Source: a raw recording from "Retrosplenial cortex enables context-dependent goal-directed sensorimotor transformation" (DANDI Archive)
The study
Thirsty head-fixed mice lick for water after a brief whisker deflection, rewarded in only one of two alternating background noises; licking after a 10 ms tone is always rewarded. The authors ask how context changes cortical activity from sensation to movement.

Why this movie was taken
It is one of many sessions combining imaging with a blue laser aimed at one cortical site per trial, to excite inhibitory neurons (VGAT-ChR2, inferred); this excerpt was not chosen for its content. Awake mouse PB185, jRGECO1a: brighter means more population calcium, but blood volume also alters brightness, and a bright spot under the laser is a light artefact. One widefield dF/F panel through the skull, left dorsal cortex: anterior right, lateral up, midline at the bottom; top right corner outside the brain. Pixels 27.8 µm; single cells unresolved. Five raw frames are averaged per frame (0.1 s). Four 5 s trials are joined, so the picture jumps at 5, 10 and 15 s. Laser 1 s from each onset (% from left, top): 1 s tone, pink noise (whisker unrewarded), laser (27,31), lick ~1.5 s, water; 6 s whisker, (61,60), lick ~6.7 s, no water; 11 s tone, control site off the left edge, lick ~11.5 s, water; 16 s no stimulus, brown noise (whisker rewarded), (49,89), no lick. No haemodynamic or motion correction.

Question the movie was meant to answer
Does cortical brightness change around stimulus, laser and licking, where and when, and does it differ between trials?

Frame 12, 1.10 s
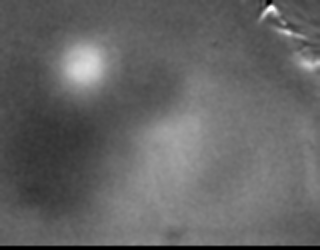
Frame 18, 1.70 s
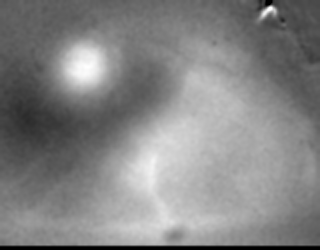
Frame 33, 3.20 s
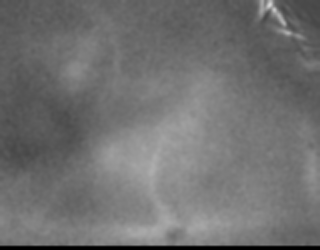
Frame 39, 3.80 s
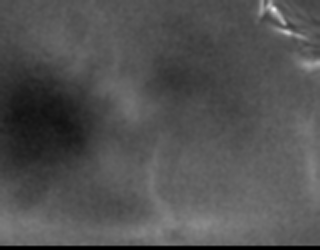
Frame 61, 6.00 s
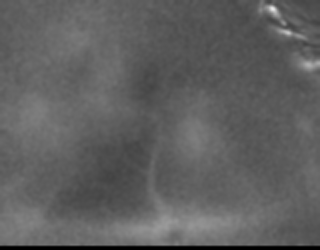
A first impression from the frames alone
A probable surface vein brightens within about half a second of licking, stays bright for seconds, then reverses to dark in the quiet trial. Seen: the line is not evident at 1.1 s, is sharp at 1.7 s and extreme at 2.2 s with the midline. It stays visible through 5.1 to 8.5 s, is faint at 9.0 to 9.6 s, absent at 10.2 to 10.8 s, back at 11.9 s, and dark at 17.6 to 18.1 s. Along most of its length it is a single line without a dark partner, so simple sideways shift is not an obvious explanation. Established: blood absorbs the light used, so less blood in a vessel should brighten it; functional hyperaemia usually takes longer and adds blood. Inference: movement, body pressure or brain displacement may squeeze blood out of superficial veins during licking and let them refill at rest. If so, the line would report body or intracranial pressure, and part of the medial central and midline rise would be mechanical or vascular.

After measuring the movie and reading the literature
A brain-surface vein's brightness drifts, not lick-locked
A vein on the mouse brain surface really does brighten and dim over seconds, but only 3 of 10 licks were followed by a clear brightening and a mouse without a calcium sensor shows a similar, smaller change, so it is best read as ordinary blood-related contamination rather than a lick signal.

What would decide the cause could not be run: there is no raw fluorescence, reflectance, vessel diameter, body video or pressure. What follows is seen unless marked as inference.

A curved line running to the midline brightens and dims in this movie. It is part of a branching tree, and its shape and drainage suggest a vein (inference). Its contrast against the flanks changes by 0.5-1.1% within each of 4 trials, while the largest of 17 control paths reaches 0.19%. The profile keeps its centre within 1 px and mostly a width near 0.22 mm in bright and dark phases, and 4 of 5 other branches follow it. This argues against sideways shift, although some local motion exists, and broad defocus is not excluded. Averaging, smoothing and percentile subtraction cannot create these changes, but they make bright and dark relative, and the splices break the claimed persistence.

The lick link fails on counting. In trial 1 the rise begins before the lick, and in trial 2 the line is already near its maximum; only trial 3 clearly fits. Over 10 licks in four movies, 3 were followed by a clear rise at 0.3-0.7 s and 2 by a fall; a permutation against random times in the same movies gives p=0.25. With ten licks a weaker link is not excluded. Swings of about 0.85-0.9% also occur in two trials without a recorded lick response.

The variation is general: the main vessel exceeds its controls in 5 of 5 other movies, two trials only narrowly, and vessels in other mice were chosen because they varied. It occurs without the laser. One vessel in the single tdTomato mouse also gains contrast in its lick trial, so calcium is not required, but there the vein falls less than the tissue rather than rising. A second tdTomato vessel shows nothing, and a third partly tracks tissue brightness.

My inference, about 75%, is blood absorption in a draining vein in data for which no haemodynamic correction is described. Less blood, from pressure, and better-oxygenated blood after activity remain equally open; that deoxyhaemoglobin absorbs more in these bands is established knowledge, not tested here. Lag analyses gave no consistent direction.

The passages read in the source paper do not discuss the line. The nearest paper reports an early haemoglobin fall in draining veins at locomotion onset, and vessel absorption in calcium-insensitive fluorescence is published. Only the setting is new. The use is a caution: slow medial and midline rises in these movies may contain a vascular part. It does not bear directly on the authors' first-120-ms analyses.

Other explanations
1. Sideways motion as main cause, ~5%. Against: symmetric fixed profile, 4 of 5 branches at several angles share sign. For: a dark partner on the upper line at 7.6 s and a shift term up to ~0.4 in rec_16214007.
2. Axial motion/defocus, ~8%. No opposite lobe within 10 px, but broad blur is not excluded without raw frames.
3. Stray light or dF/F division by low vessel F0, ~3%. Line contrast regressed on flanks within trials gives slope 0.04, R2 0.12 in main and opposite slopes elsewhere; it is not a fixed gain. No clear step at laser off (0.72 to 0.65; 1.37 to 1.32); present without laser in rec_16214007. Exception: the tdTomato posterior line has slope 0.149, R2 0.37, so an optical gain may contribute there. Trial 1 onset coincides with laser onset.
4. Neuronal calcium along the line, ~2%; calcium in the flanks altering the contrast is likelier as a contributor.
5. Tissue, not vein, changes (vein darkens less than tissue), ~10% as main account; fits tdTomato.
6. Lick-locked squeezing then refill at rest, as first written: not supported; 3 of 10 licks, permutation p=0.25, and onset precedes the lick in 2 of 3 main trials. Small sample, so a weaker movement link is not excluded.

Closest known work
Nearest: PMC11931294 (opened). Draining veins off the sagittal sinus show an early total-haemoglobin fall at locomotion onset (-2.77%, SD 2.56), then a rise; 2343 events. Pressure compression is proposed, not measured. Same: vessel type, early sign, small size, later reversal. Differs: locomotion and optical spectroscopy. Left as new here: only the setting (red fluorescence in a licking task), in a few excerpts.
PMC12119086 (opened): vessel absorption alters calcium-insensitive GFP fluorescence, including vessel-shaped patterns and a sagittal sinus contribution; chewing and licking move the brain. Same artefact class; different fluorophore and behaviour.
PMC4181491 (opened): most dural vessels constrict and pial vessels dilate in locomotion. The pial result has the opposite sign if this is a pial vein.
PMC11177117 (opened): jRGECO1a widefield with haemoglobin reflectance; background.
PMC8802326 (listing only): fidgeting drives haemodynamic signals.

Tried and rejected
Lick-locking: 3 of 10 rise, 2 of 10 fall; permutation p=0.25 and 0.72. Size of change after licks regardless of sign: p=0.16 and 0.72, also no link. Laser locking: no clear step at laser off and present without laser. Fixed gain with tissue brightness: R2 at most 0.12 for the main vessels, but 0.37 for one tdTomato line. Top-right flicker as movement proxy: inconsistent (0.53 at 0.5 s lag in main, about 0.1 in rec_16214007, -0.55 at 3 s in rec_16214017). Lag to global dF/F: inconsistent in sign. First principal component isolated the tree in main but not in every movie. Registration was not possible on dF/F; even/odd profile fits were used instead.
Processing: 5-frame averaging and 0.8 px smoothing cannot make a line appear and reverse; they limit onset timing to about 0.1 s. The per-pixel 25th percentile adds a fixed offset, so it sets which times look bright or dark but not the change. Splicing produces the jumps at 5, 10 and 15 s and breaks any claim of continuous persistence.

